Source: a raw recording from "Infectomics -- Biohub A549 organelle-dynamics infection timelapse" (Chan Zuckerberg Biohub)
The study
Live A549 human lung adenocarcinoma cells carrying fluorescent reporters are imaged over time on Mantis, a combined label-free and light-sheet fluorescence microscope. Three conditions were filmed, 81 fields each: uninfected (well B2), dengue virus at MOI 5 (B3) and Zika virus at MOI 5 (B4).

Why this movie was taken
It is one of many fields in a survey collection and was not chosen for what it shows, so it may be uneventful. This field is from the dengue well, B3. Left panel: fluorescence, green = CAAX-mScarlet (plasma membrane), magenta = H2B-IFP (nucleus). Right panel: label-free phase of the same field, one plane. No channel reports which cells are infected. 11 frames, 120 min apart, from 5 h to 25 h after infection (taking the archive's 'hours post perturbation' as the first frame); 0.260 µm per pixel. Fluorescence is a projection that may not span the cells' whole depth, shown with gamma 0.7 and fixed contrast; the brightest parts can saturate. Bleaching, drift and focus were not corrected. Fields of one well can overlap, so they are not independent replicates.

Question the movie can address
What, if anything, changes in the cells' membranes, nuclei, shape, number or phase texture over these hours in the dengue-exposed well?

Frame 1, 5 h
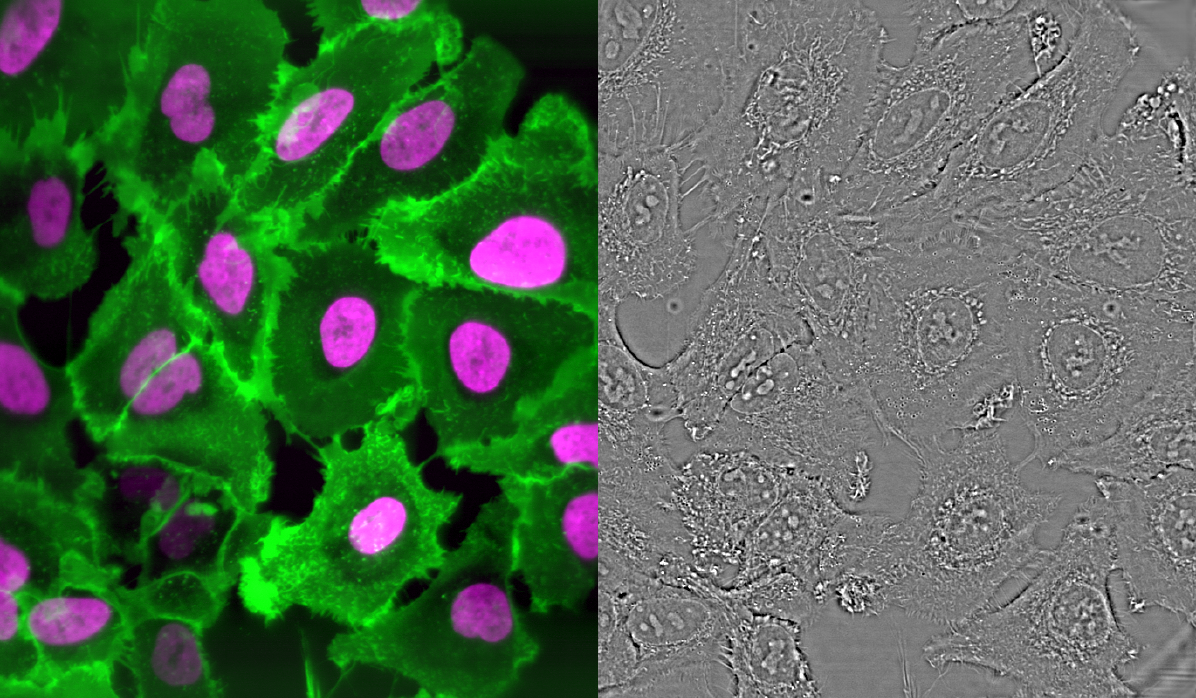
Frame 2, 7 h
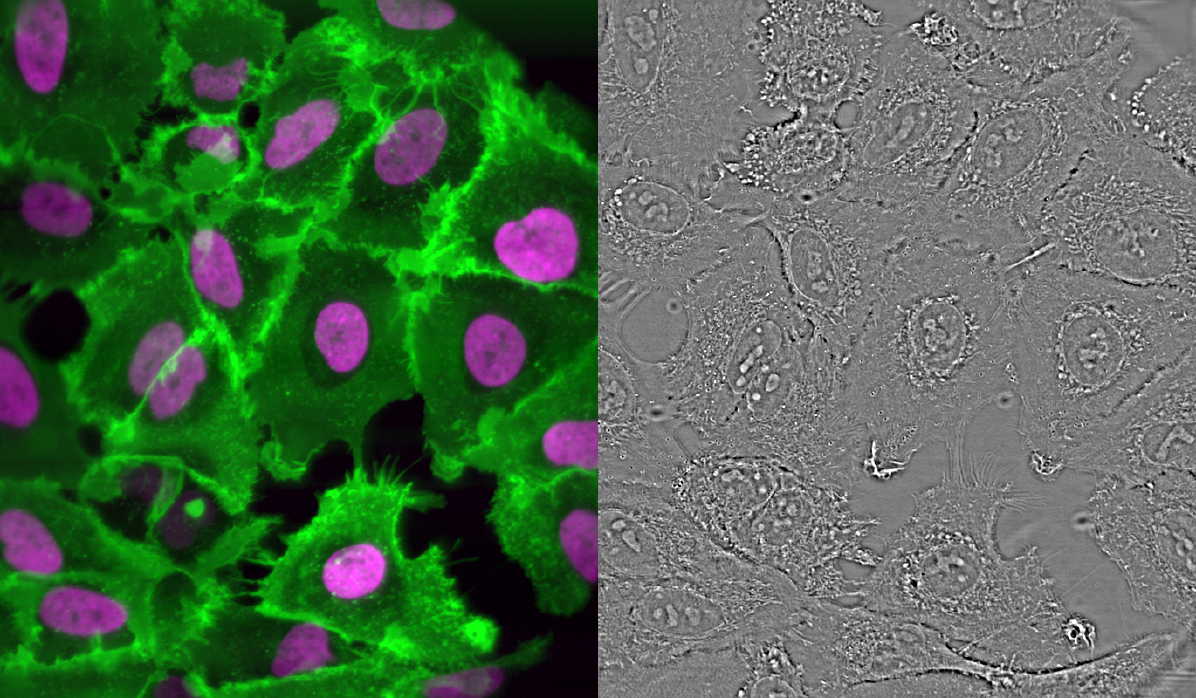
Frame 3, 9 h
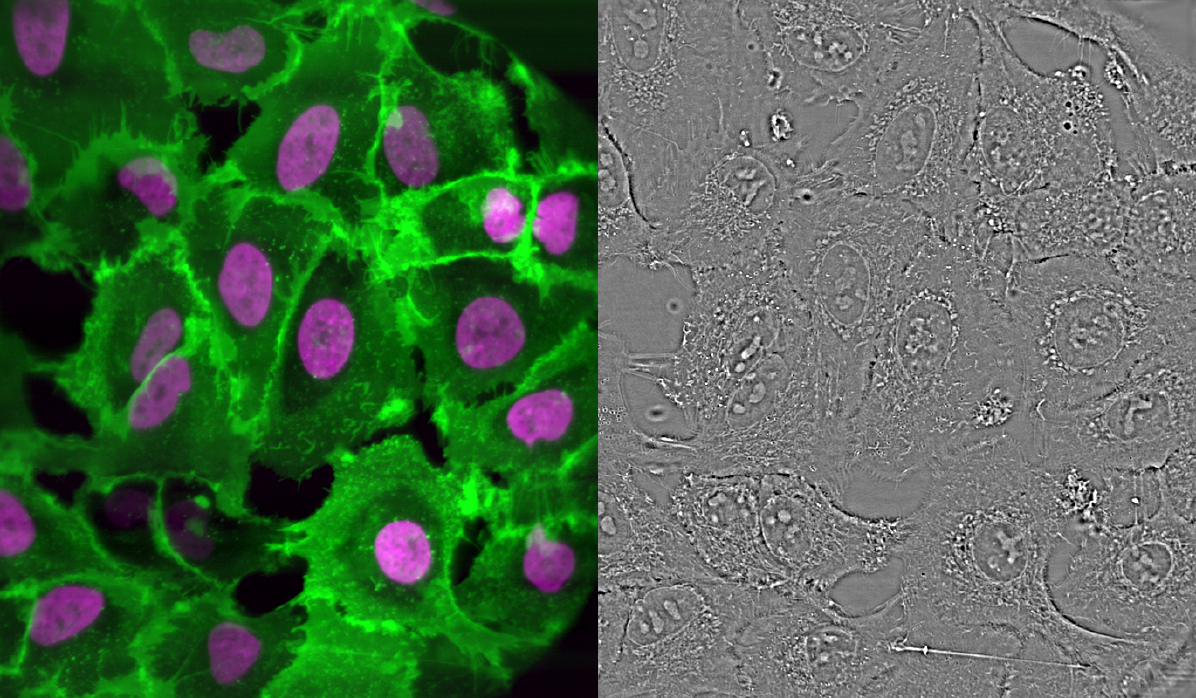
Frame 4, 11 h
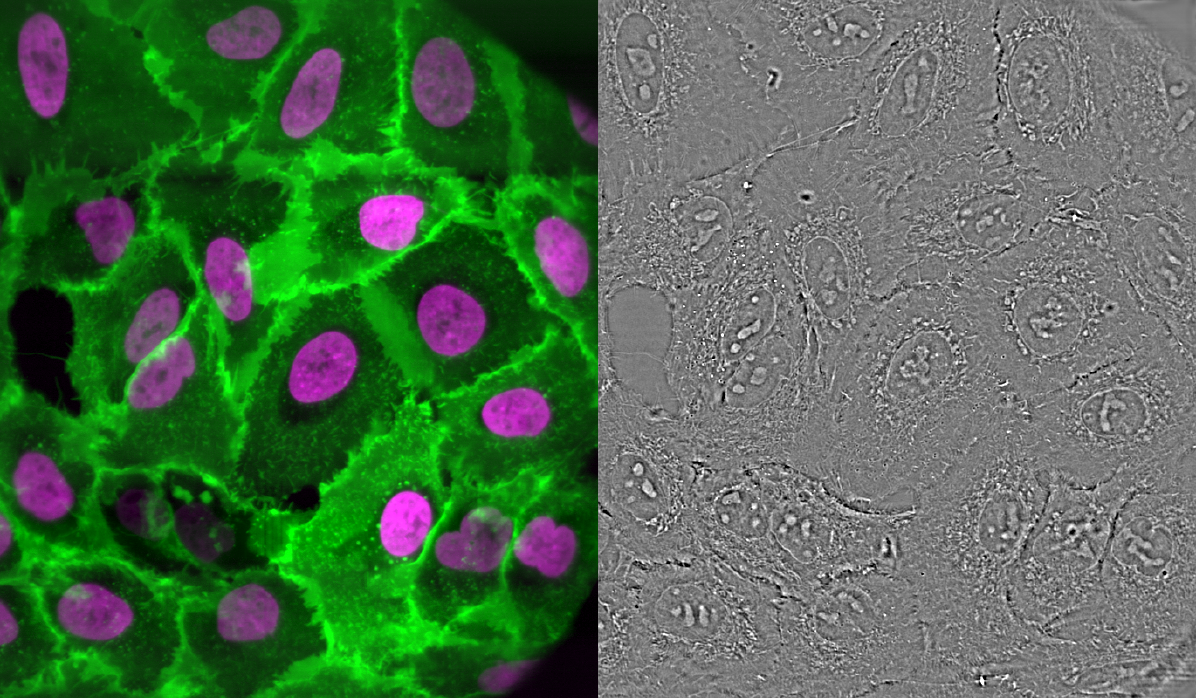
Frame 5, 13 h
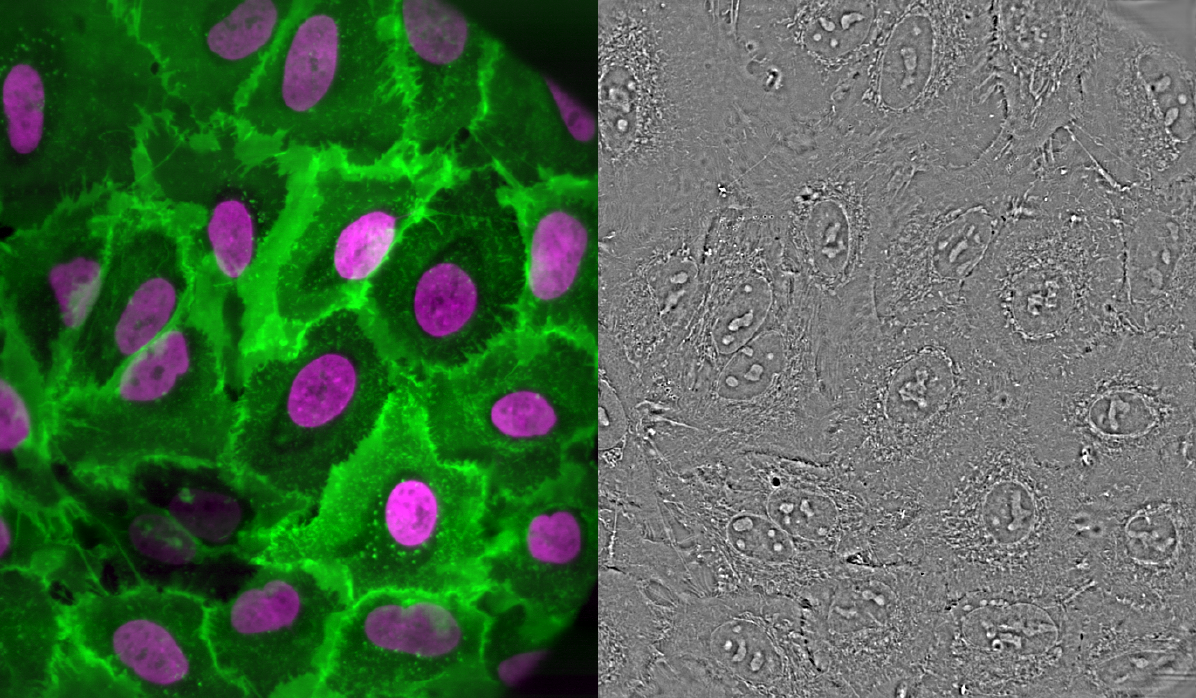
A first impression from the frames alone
Two adjacent, similarly labelled cells divide within about 2 h of each other, and both leave chromatin outside the nuclei. Seen: the two cells sit side by side from 5 h with similar H2B and CAAX levels. Both nuclei broaden through 13-15 h. One is in prometaphase at 15 h, and both have become daughter pairs by 17 h. Each pair then shows a small H2B-positive body. Inference: near-synchrony plus matched labelling suggests they are sisters, so the shared error may be inherited (replication stress, a damaged or dicentric chromosome, or tetraploidy from the parent) and not two independent accidents. The notes treat the divisions separately and do not raise a lineage link. Their birth precedes the movie, so sisterhood is unproven, and adjacent cells could divide together by chance.

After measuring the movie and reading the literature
Neighbouring cells both leave chromatin outside daughter nuclei
Two neighbouring cells divided within about two hours of each other and each left small chromatin bodies outside the daughter nuclei, but whether the two cells are sisters or share an inherited cause was not filmed, and a differently labelled neighbour and an uninfected field show related errors.

The deciding test comes first: whether these two cells are sisters needs their birth on film, and it precedes the movie. An inherited cause is therefore untested.

What is seen is sound. Two of two adjacent central cells, 35-42 µm apart, divide within about 2 h and leave H2B-positive bodies outside the daughter nuclei. At 15 h the upper is in prometaphase and the lower has one coarse-textured nucleus; both are pairs at 17 h. The upper pair has two bodies, the lower one, with a fine thread towards its sister at 19-21 h. All three are seen in 5 of 5 frames to 25 h, far above background. They look like micronuclei, but no envelope or DNA marker proves it, and anaphase was not imaged.

The evidence for kinship is weak. H2B agrees closely at 5 h, in a partly saturated frame, but falls to a ratio of 0.84 by 13 h, when 27% of nucleus pairs match as well. Filmed daughter pairs span 0.80-1.90. Near-synchrony with one of six neighbours is expected 26-66% of the time under approximate rates.

A third, brighter neighbour divided at 7-9 h and left a bridge from 11 to 15 h, so error is not confined to the matched pair. That makes 3 of 5 divisions here, one of the other two followed through only one daughter. Elsewhere about 9 divisions left no clearly free body, but this contrast shifts from p = 0.014 to 0.33 with the scoring of doubtful events, and my detector missed 12 of 15 known body-frames. An uninfected field has a long bridge, another has lobed daughters, and a Zika-field nucleus buds in interphase. No channel marks infection, so dengue cannot be blamed.

Could the display have made this? A projection can hide bodies above or below nuclei, so error counts are minimum estimates, and can place a neighbour's body beside a nucleus, so which daughter owns each is inferred. It is unlikely to create three bodies that appear after division and persist for 8 h. Two-hour sampling hides anaphase and the true interval between divisions.

I favour separate errors in an unstable line (0.6) over an inherited error in sisters (0.2) or a local cause (0.15). The record has no paper. Nearest is PMC2851613, where HeLa pedigrees show the same structures and passage of disorders to descendants; bridges lasting into interphase are in PMC7347108. What is left is one pair of unknown kinship.

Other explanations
1. A and B are sisters sharing an inherited defect: about 0.2. For: adjacency, close H2B at 5-7 h, <2 h apart, 2 of 2 err. Against: match weakens by 13 h, label does not reliably mark daughter pairs, D2 erred too. The deciding test, tracking their birth, cannot be run. Sisterhood alone is likelier (about 0.35, a judgement).
2. Local or field-wide cause (light, crowding, unstable subclone, infection): about 0.15. For: 3 of 5 divisions. Against: the contrast is not robust; related events occur in uninfected fields. Dengue-specific error is a subset, below 0.05, and cannot be tested without an infection marker.
3. Some bodies arose by budding after mitosis, not by lagging at anaphase. Compatible with the other explanations, so not given a share: A's outer body starts as a bud at 17 h, and the Zika nucleus shows budding in interphase. Anaphase was not imaged.
4. Not chromatin (debris, overlapping neighbour, bleed-through): about 0.05. Against: the bodies follow division, persist 8 h and stand out in H2B.

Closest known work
Nearest: PMC2851613 (opened, passages). Pedigrees of HeLa H2B-GFP: micronuclei form from lagging chromatids or bridges, persist up to a cell cycle, and disorders pass to descendants. Same structures and lineage idea; differs in cell line, hydroxyurea and known pedigrees. Left as new: only an anecdotal adjacent A549 pair of unknown kinship.
PMC12176655 (opened, passages): heritable DNA damage tracked over generations in U-2 OS; the passages read do not test co-occurring segregation errors in sisters.
PMC6039982 (opened, passages): A549 sisters tend to share mode of death under yessotoxin; different outcome.
PMC7347108 (opened, passages): bridges persist into interphase and break by actomyosin force; broken-bridge chromosomes often form micronuclei at the next mitosis. Matches D2 in form; bridges there were induced.
PMC6505630 (abstract only): micronuclear chromosomes missegregate again.
PMC5472572 (abstract only): dengue and cGAS through mitochondrial DNA; not micronuclei.

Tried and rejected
- Label similarity as a kinship test: significance fades with time and filmed daughter pairs span 0.80-1.90, the extremes from D2, affected by overlap, saturation and the field edge.
- Projected H2B as DNA content: daughters sum to more than the mother (A 1356 to 1726; B 1480 to 2008). Tetraploidy not testable.
- Uniform small-body detector, run at the check: finds 3 of 15 known body-frames and also edge fragments and dying nuclei, so its hit counts (main 6, others 9, 10, 4, 0, 13) are not rates.
- Bridge line profiles: patchy; bridge calls rest on images.
- Clustering p value: depends on how doubtful cases are scored (0.014 to 0.33).
- One sister measurement merged two nuclei (B_3_000007, frame 5) and was discarded; the control bridge pair (0.64) was excluded because its division was not filmed.
- Frame 1 is brighter and partly saturated, so the 0.99 ratio is the least reliable.

